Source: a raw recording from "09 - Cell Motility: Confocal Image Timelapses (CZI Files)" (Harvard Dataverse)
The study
Cells carrying a constitutive red reporter were imaged hourly in hydrogels (3D culture inferred). The conditions are Control, Stiff and CondMed (inferred: untreated, stiffened gel, conditioned medium), each with three gels and three fields per gel, in four sessions. Species, cell type, gel composition and the meaning of hour 0 are not stated.

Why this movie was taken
It is one of many recordings made for cell tracking, not chosen for an event. It shows Control gel 2, field 1, last session: 10 frames, 1 h apart, labelled 65-74 h (file clocks suggest up to 1 h earlier). Confocal, 10x/0.30; each panel shows the same 639 µm field, 1.07 µm/pixel. Left: red reporter in grey, maximum projection of 27 planes (nominal step 5.67 µm), so depth is lost. Right: the same signal in red over brightfield, middle plane only, used to follow gel drift. Drift in xy and focus is uncorrected; motion shared by the whole field is gel or stage drift. Cells can brighten or fade by changing depth, the brightest parts saturate, and lack of red does not mean lack of reporter. Large round outlines are unidentified.

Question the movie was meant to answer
Do individual cells move or change shape in a control hydrogel over these hours, once shared drift is discounted?

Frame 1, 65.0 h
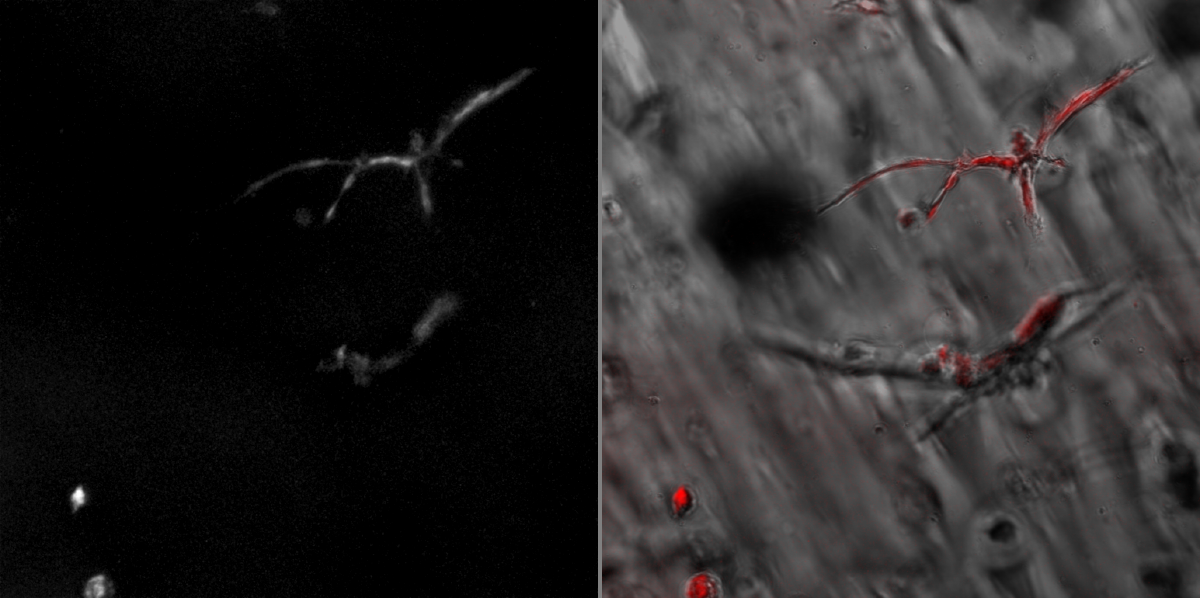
The system is a sparse population of reporter-carrying cells, apparently embedded in a 3D hydrogel. In other 3D gels, a cell spreads by pushing out actin-rich protrusions, gripping the matrix where adhesion sites exist, and pulling with actomyosin. In a tight mesh it must also degrade, deform or squeeze through the network, so long shape and real displacement are separate achievements. This control gel supplies the baseline: do cells still extend, retract or travel this late in culture?

At 65 h the population is in two states. An elongated, branched network spans roughly 330 µm, with tapering arms and short side branches. That is long for one cell, so it may be several cells joined end to end; the reporter fills them all alike and cannot show the borders. A second assembly below it has dimmer reporter in its middle, while brightfield shows arms reaching well beyond, belonging either to weakly reporting cells or to parts outside the focal plane. By contrast, a few compact cells, about 20–30 µm across, reach out no obvious processes; they could be confined, newly divided, quiescent or dying. The long arms imply earlier spreading, but one frame cannot show whether it continues.

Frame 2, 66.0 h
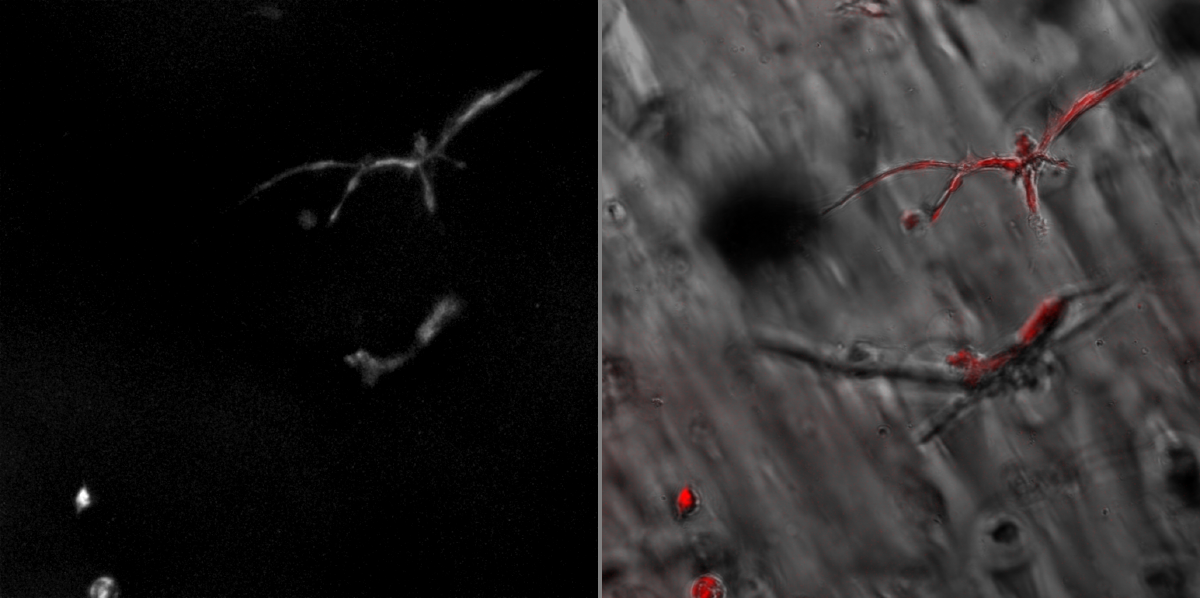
Two cells, or cell parts, are pulling in one end. In the lower assembly, the reporter-filled lobe next to the long left-hand arm has withdrawn toward the body by about 23–25 µm in the hour, after discounting about 4 µm of drift shared by the whole field. The opposite end only drifted, so the cell has shortened rather than travelled. Brightfield lost the lobe's outline as well, so a small focus change is a poor explanation. Retraction probably means that adhesions released and actomyosin drew the cytoplasm back, since myosin II supplies the force for active retraction in other cells (PMC6863396), although a separate fragment that merged or faded could look similar.

The neighbouring arm did not follow, which suggests that it belongs to another cell or is anchored independently. Because the projection shows no reporter there either, my earlier focal-plane explanation weakens, and weak reporter is more likely.

The upper network kept its overall layout, but reporter in its downward side branch now ends about 6 µm nearer the junction, possibly a slower withdrawal. The compact cells stayed compact and in place; the angular one shows a faint, thin upper point about 7 µm long.

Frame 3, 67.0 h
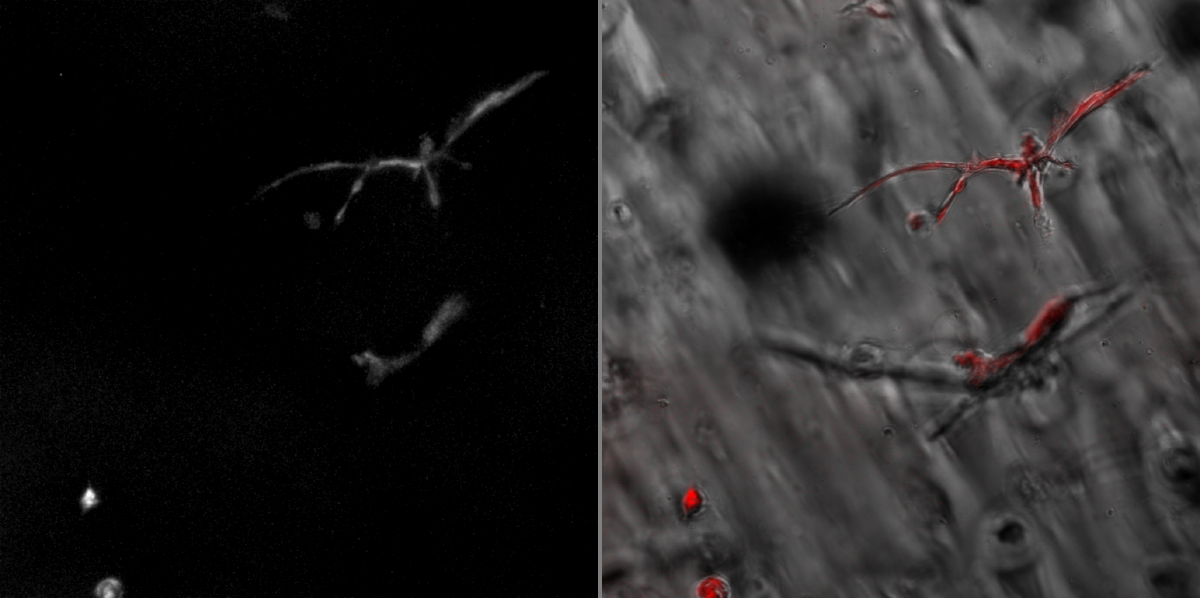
The lower cell's fast retraction has stopped. Its reporter-filled body did not re-extend and shortened by no more than 2–3 µm beyond the roughly 6 µm drift shared by the whole gel. The earlier withdrawal therefore looks like one brief episode, probably ending at a new balance between contractile pull and the remaining adhesions, rather than steady rounding or collapse. It has not become forward movement.

The upper network remodels locally while its outer left tip and branch points keep their places. Reporter in its downward side branch ends another 6–7 µm nearer the junction, about 13 µm short of its 65 h position, and the smooth, filled part of the branch shortens in brightfield too. Withdrawal of the process is the likelier reading, because the projection spans many planes. Granular material beyond the tip stays put, but it was there at 65 h and could be residue or a thin attached remnant. Close by, a short side process on the central bar has lengthened, reaching about 12 µm in reporter and standing out more strongly in brightfield. The same network is thus withdrawing one process while extending another.

The free end of one lower, weakly reporting arm has drawn in by about 6 µm, seen only in one brightfield plane. The compact cells stay in place.

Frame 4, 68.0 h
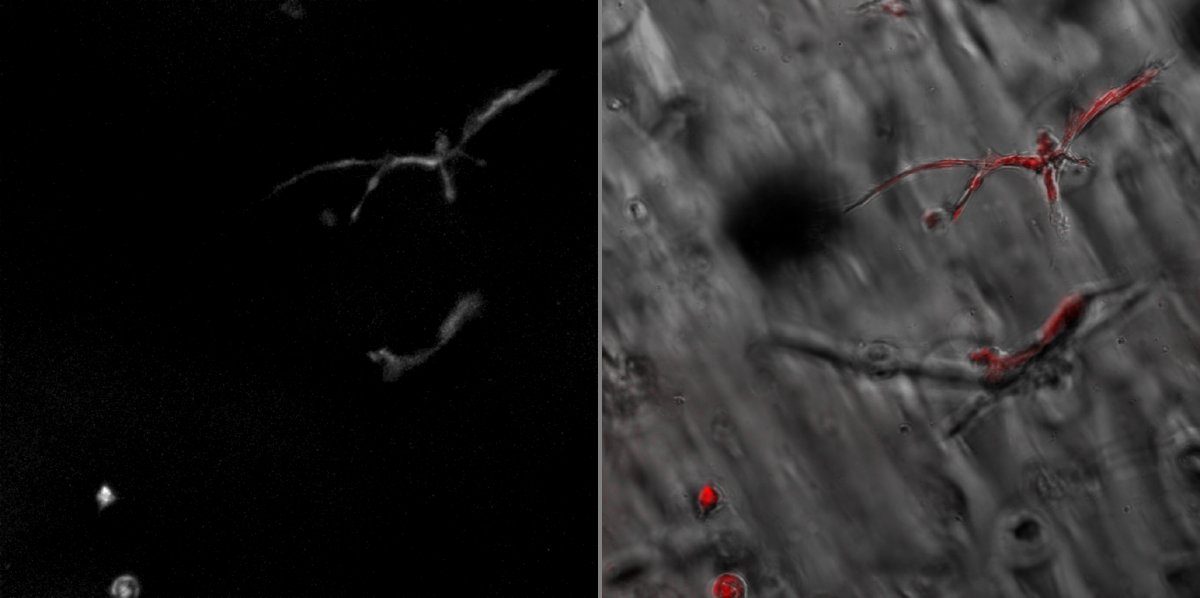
The upper network withdraws a short side process this hour, while no cell visibly migrates. Everything shifts about 17 µm together, including the compact cells, the unlabelled round outlines and the dark body in the gel. This is gel or stage drift, although a single track would look like a fast-moving cell.

Relative to the gel, the short process beneath the central bar, which reached about 12 µm at 67 h, has lost both its reporter and its brightfield outline. It has therefore probably been drawn back into the cell, as an exploratory protrusion would be if it failed to anchor. Reporter in the neighbouring downward branch ends another 3–4 µm nearer the junction, a small step that continues its earlier withdrawal. The upper right arm's reporter may also end 5–6 µm shorter, near the limit of what can be called. The left tip and branch points hold.

The lower cell's reporter-filled body keeps its length for a second hour, which supports a brief retraction followed by a stable hold, probably with contractile pull balanced by its remaining adhesions. The long weakly reporting arm seems to reach farther left, but a faint continuation was already there at 67 h, so a focus change is likelier than growth.

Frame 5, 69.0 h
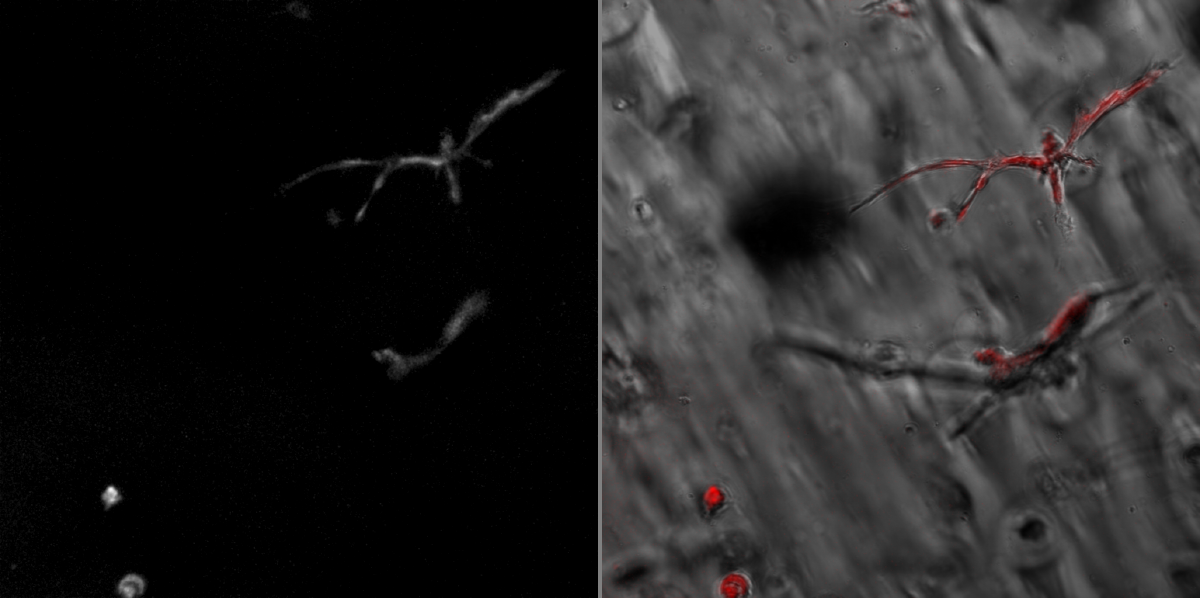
The upper network regrows the short side process it had withdrawn: a thin, weakly filled projection has returned at the same place beneath the central bar, in both reporter and brightfield. Protrusive activity therefore continues at a fixed site, even though no cell visibly migrates. The whole gel has drifted roughly 6 µm sideways, and the branch points, long arms and compact cells moved with it.

Reporter in the neighbouring downward branch withdraws no further. It also does not refill the part it left, so its shortening now looks like a finished, lasting withdrawal. The lower cell's reporter-filled body keeps its length for a third hour, and the weakly reporting arm beside it gains no reach. The outer left arm's reporter looks fainter at its far end, but its brightfield tip stays put, so this is not retraction; signal dims across much of the field, and in other control gels at this time, which points to the recording rather than the cell.

The angular compact cell looks rounder, with its thin upper and lower points no longer visible. Small points may have been drawn in, but the overall dimming could hide them too. Holding shape probably reflects lasting anchorage, though turnover of adhesions cannot be seen here.

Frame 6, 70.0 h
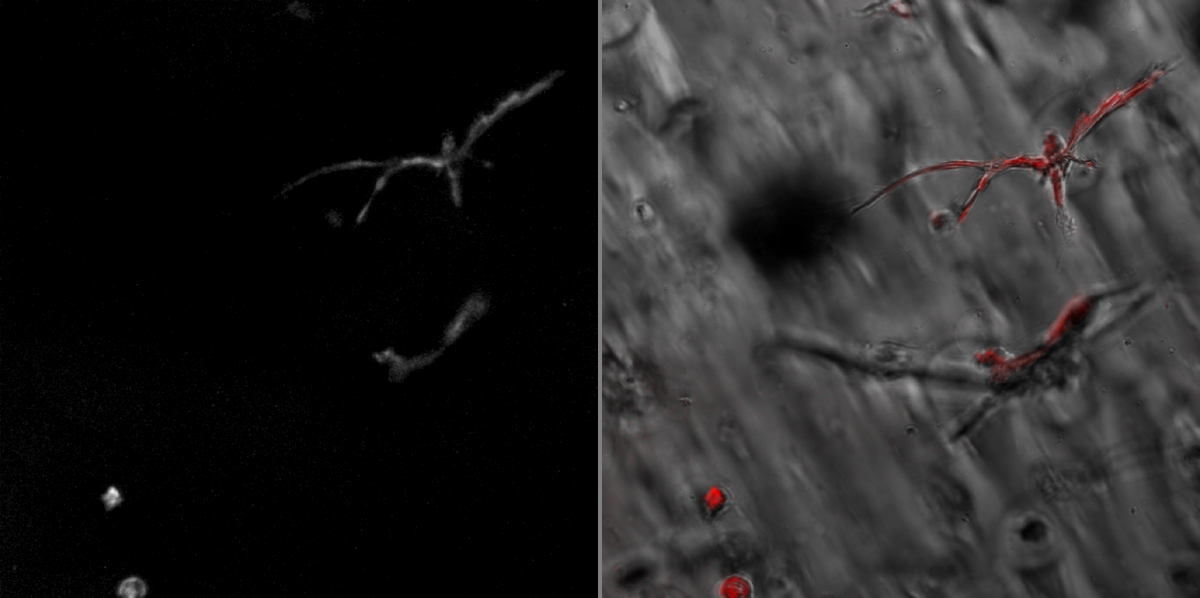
The cells keep their anchored, spread shapes for another hour, with no visible migration. Shared gel drift falls to under 2 µm, which makes this a cleaner test than the last two intervals. The upper network's outer left tip moves only with nearby unlabelled outlines, and its branch points hold. The regrown side process beneath the central bar persists in brightfield, although reporter fills less of its outer part. The downward branch neither regrows clearly nor withdraws further. The lower cell's reporter-filled body neither shortens nor re-extends, and the weakly reporting arm beside it gains no reach. Contractile pull and adhesion probably remain balanced, although a stiff, long-lived process could also hold its shape with little active tension.

The compact cell that looked rounder at 69 h is angular again, so I withdraw sustained cortical contraction as a reading. A small focus change or a brief fluctuation at the cell edge fits better, and the cell still puts out no long process. In the upper network, the shaft of the short right-hand process has dimmer reporter, but its tip stays filled and in place, so it has not retracted.

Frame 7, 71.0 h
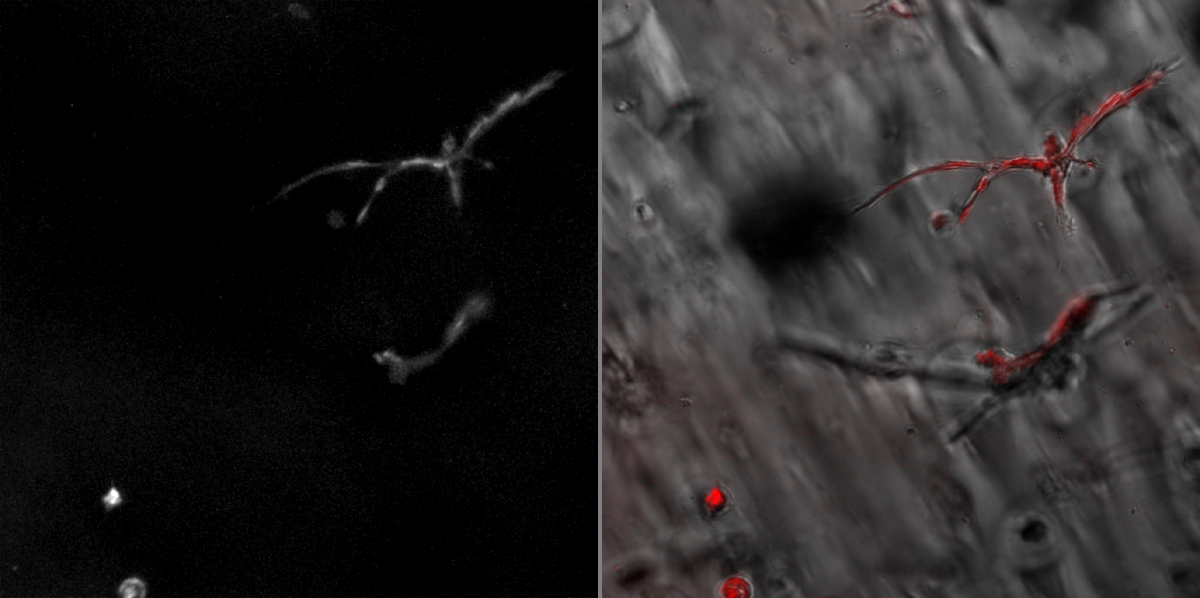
The upper network has again drawn back the short side process beneath its central bar, which loses its brightfield outline and most of its reporter. This second withdrawal at the same site fits repeated probing of the gel without lasting attachment. It happens while almost every signal in the field brightens and shared drift is only about 0.5 µm, so dimming or drift cannot explain it.

The larger structure remains anchored, and no cell visibly migrates. Reporter shows again along more of the outer left arm, while its brightfield tip stays put, so the arm has not grown. The downward branch stays short. The lower cell's reporter-filled body again keeps its length, now five hours after its one shortening.

The angular compact cell stays where it was but again shows a faint point, about 6–7 µm long, on its upper edge, where one was visible at 66 and 67 h. It is probably putting out a thin, short protrusion from time to time without spreading. Its brightening is no evidence of more reporter production, because background rises here and in other control gels at the same hour.

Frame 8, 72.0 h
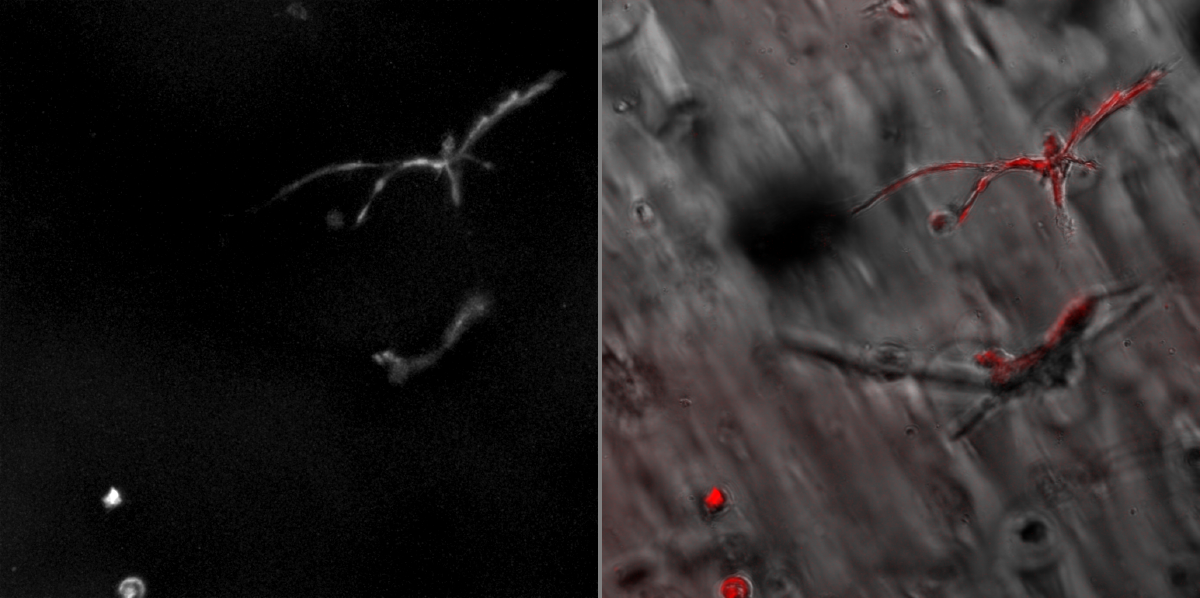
The upper network extends its short side process again: about 10 µm of reporter-filled projection, with a matching brightfield outline, has returned beneath the central bar. Extension, loss and return at one site over a few hours show that the cell stays protrusive although its long arms stay anchored and none migrates. Shared drift is almost absent.

In the lower assembly, the unlabelled granular mass beneath the reporter-filled cell has drawn in its blunt outer knob, by roughly 10–15 µm in steps since 68 h. It could be a living cell without visible reporter that is rounding its edge, or settling debris. The reporter-filled body beside it keeps its length for a sixth hour after its one shortening.

The outer left arm has not grown, although faint, broken reporter now shows about 20–25 µm beyond where it clearly ended, with specks farther on beside the dark body. Brightfield has shown the arm that far since 65 h, so this is probably cytoplasm in a thin process, lifted into view as diffuse background rises. The specks beyond cannot be assigned to the arm.

The angular compact cell stays in place, and its thin upper point is no longer visible, so that protrusion did not last.

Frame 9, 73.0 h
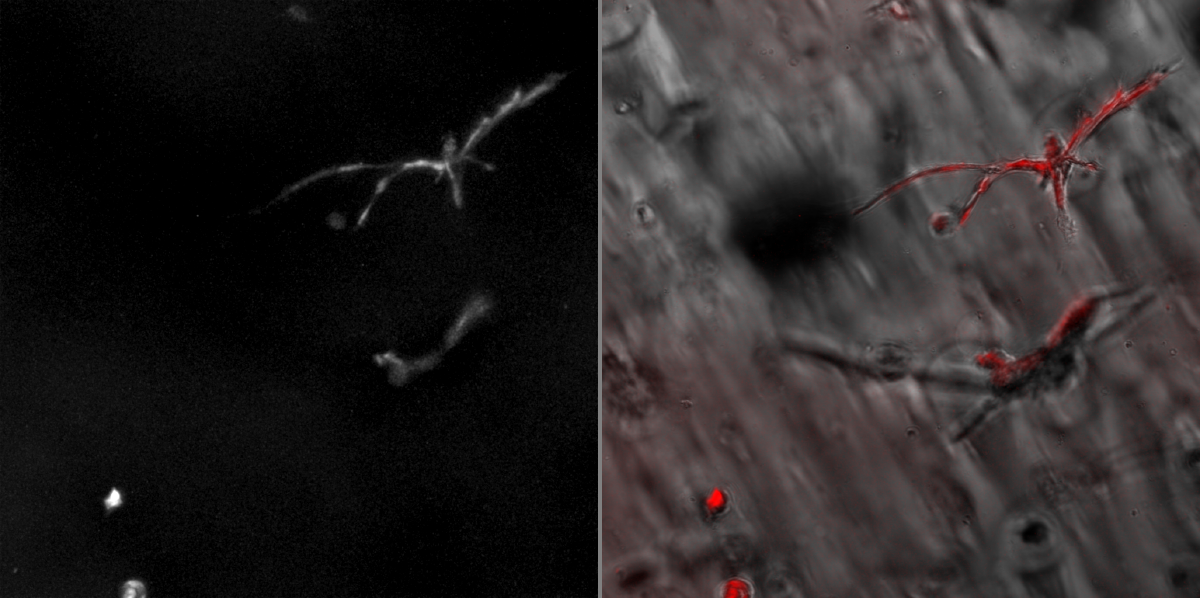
The upper right arm pushes out a new lateral protrusion, a narrow spike about 7–8 µm long on its upper edge where only a slight bulge stood at 72 h. Brightfield shows a spike in the same place, so this is a change in the cell's outline rather than brighter reporter alone. Actin polymerisation probably drives it, as in protrusions of other cells, and it could probe or grip the gel or begin a side branch. The short side process beneath the central bar also persists and is well filled, so at least two parts of the network are now protrusive.

The long arms and branch points stay anchored, and no cell visibly migrates; the whole gel shifts less than 2 µm. The lower cell's reporter-filled body keeps its length for a seventh hour, and the weakly reporting arm beside it gains no reach. Its large shortening therefore remains a single episode.

The faint reporter near the outer left arm's tip persists and is slightly stronger than at 72 h, which supports a continuous thin process already outlined in brightfield. I count neither growth nor retraction there.

The angular compact cell stays in place without a clear protrusion, so it still shows no sign of spreading.

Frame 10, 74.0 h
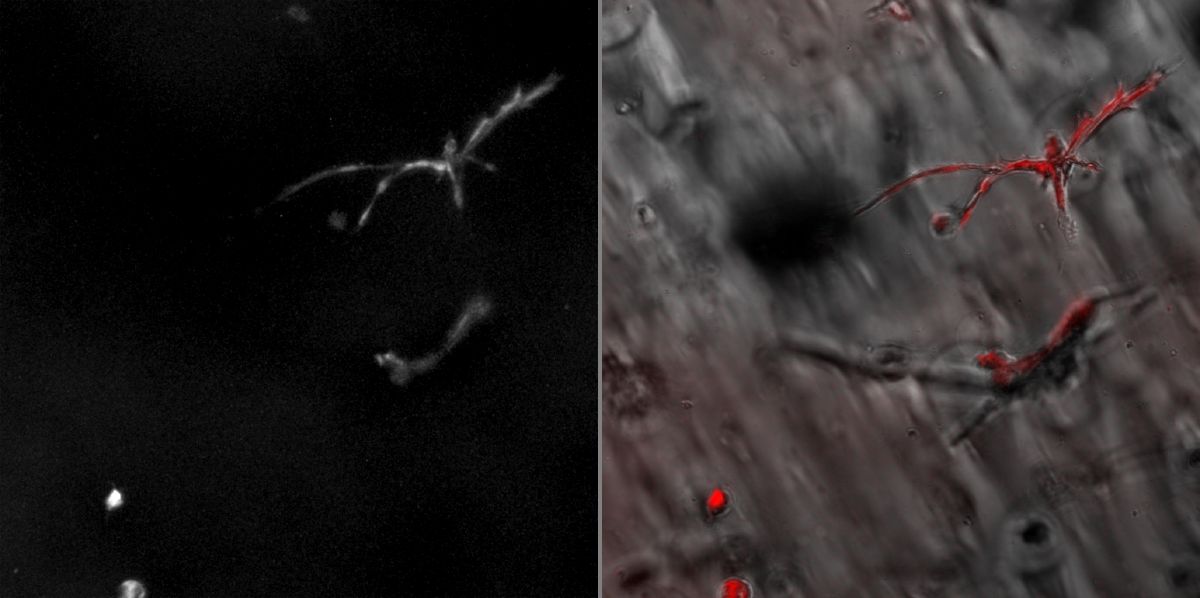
One thin arm loses its continuity while the upper network's new protrusion keeps growing. On the far side of the lower assembly, an unlabelled arm continuous at 73 h now shows a gap of about 25 µm, starting from a stretch that was already faint. The part near the body ends about 15–20 µm shorter, while the outer part stays in place. The process may have snapped or withdrawn from a still-attached tip, although one brightfield plane cannot exclude thinning or tilting. Shared drift is below 1 µm.

The lateral spike on the upper right arm has lengthened to about 10 µm, and the short process beneath the central bar persists. Reporter at that arm's far tip ends a few micrometres shorter, too little to separate from a signal change. The branch points, outer left tip and downward branch hold. The lower cell's reporter-filled body keeps its length for an eighth hour. The angular compact cell again shows a faint, thin upper point.

Over these nine hours no cell visibly migrates, but the cells are not inert: they withdraw large processes and extend small ones from anchored bodies. Anchorage, matrix confinement or lack of polarity could separate this activity from travel. Neither adhesion nor force was measured, and hourly frames would miss brief protrusions.

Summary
The cells are a sparse population in two states. Some are spread into long, branched assemblies, while others stay compact. In other 3D gels, fibroblasts spread into similar multipolar forms with adhesion proteins at their protrusion tips (PMC3857815); none of that was measured here.

Between 65 and 66 h a cell, or cell part, in the lower assembly withdrew one reporter-filled lobe by about 23–25 µm relative to the gel. The body then held its length until 74 h. Over 65–68 h the upper network's downward branch shortened by about 15 µm in three successive steps, in reporter and brightfield, and did not regrow. The many-plane projection makes a depth change unlikely.

Smaller activity continued. A side process of about 10–13 µm beneath the upper network's central bar was present at 67 h, gone at 68, back at 69–70, gone at 71 and back at 72–74. A new lateral spike on the upper right arm grew to about 10 µm over 72–74 h. The angular compact cell showed a thin upper point at 66–67, 71 and 74 h. At 74 h an unlabelled thin arm of the lower assembly lost its middle.

The branch points, long-arm positions and compact cells otherwise drifted with the gel, about 35 µm over the whole recording and 26 µm after 67 h.

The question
Answered for this field within its limits. No cell visibly migrates once shared drift is removed; the angular compact cell's centre shifts by only about 3–4 µm in nine hours. Shape does change: large processes are withdrawn, and small ones extend and retract at fixed sites. The 69–74 h frames test this best because drift was small.

Movement in depth is invisible and changes of a few micrometres are unreliable. Protrusions can grow and retract within minutes in other systems (PMC6946139), so hourly frames miss most cycles. Signal fades to about 70 h and then rises, with background, here and in two other control gels, so brightness is not a cell response. Few cells in one field cannot represent the control condition.

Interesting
1. Both large reporter-labelled retractions begin in the first hour. In one other control gel a cell lost a long process over the same hour, and in another a cell drew in processes over the first few hours. Handling, temperature or the start of illumination might trigger them, or the match may be chance. Low to moderate confidence. Test by comparing the start of every session and repeating after a longer equilibration. Granular material beyond the shortened branch could be retraction residue or debris; a membrane dye would help distinguish them.

2. The short side process extends, vanishes and returns at one site, apparently without lasting attachment. The cycling is clear in two channels; the cause is unknown. Test with actin and adhesion reporters every minute or so, varying adhesive ligand and degradability of the gel.

3. Protrusion continues without travel, and spread and compact cells coexist without converting. Anchorage, confinement or lack of polarity could each explain this. Test with viability dye, adhesion staining, local stiffness mapping and an Arp2/3 inhibitor, which should reduce the late lateral spike if branched actin drives it.

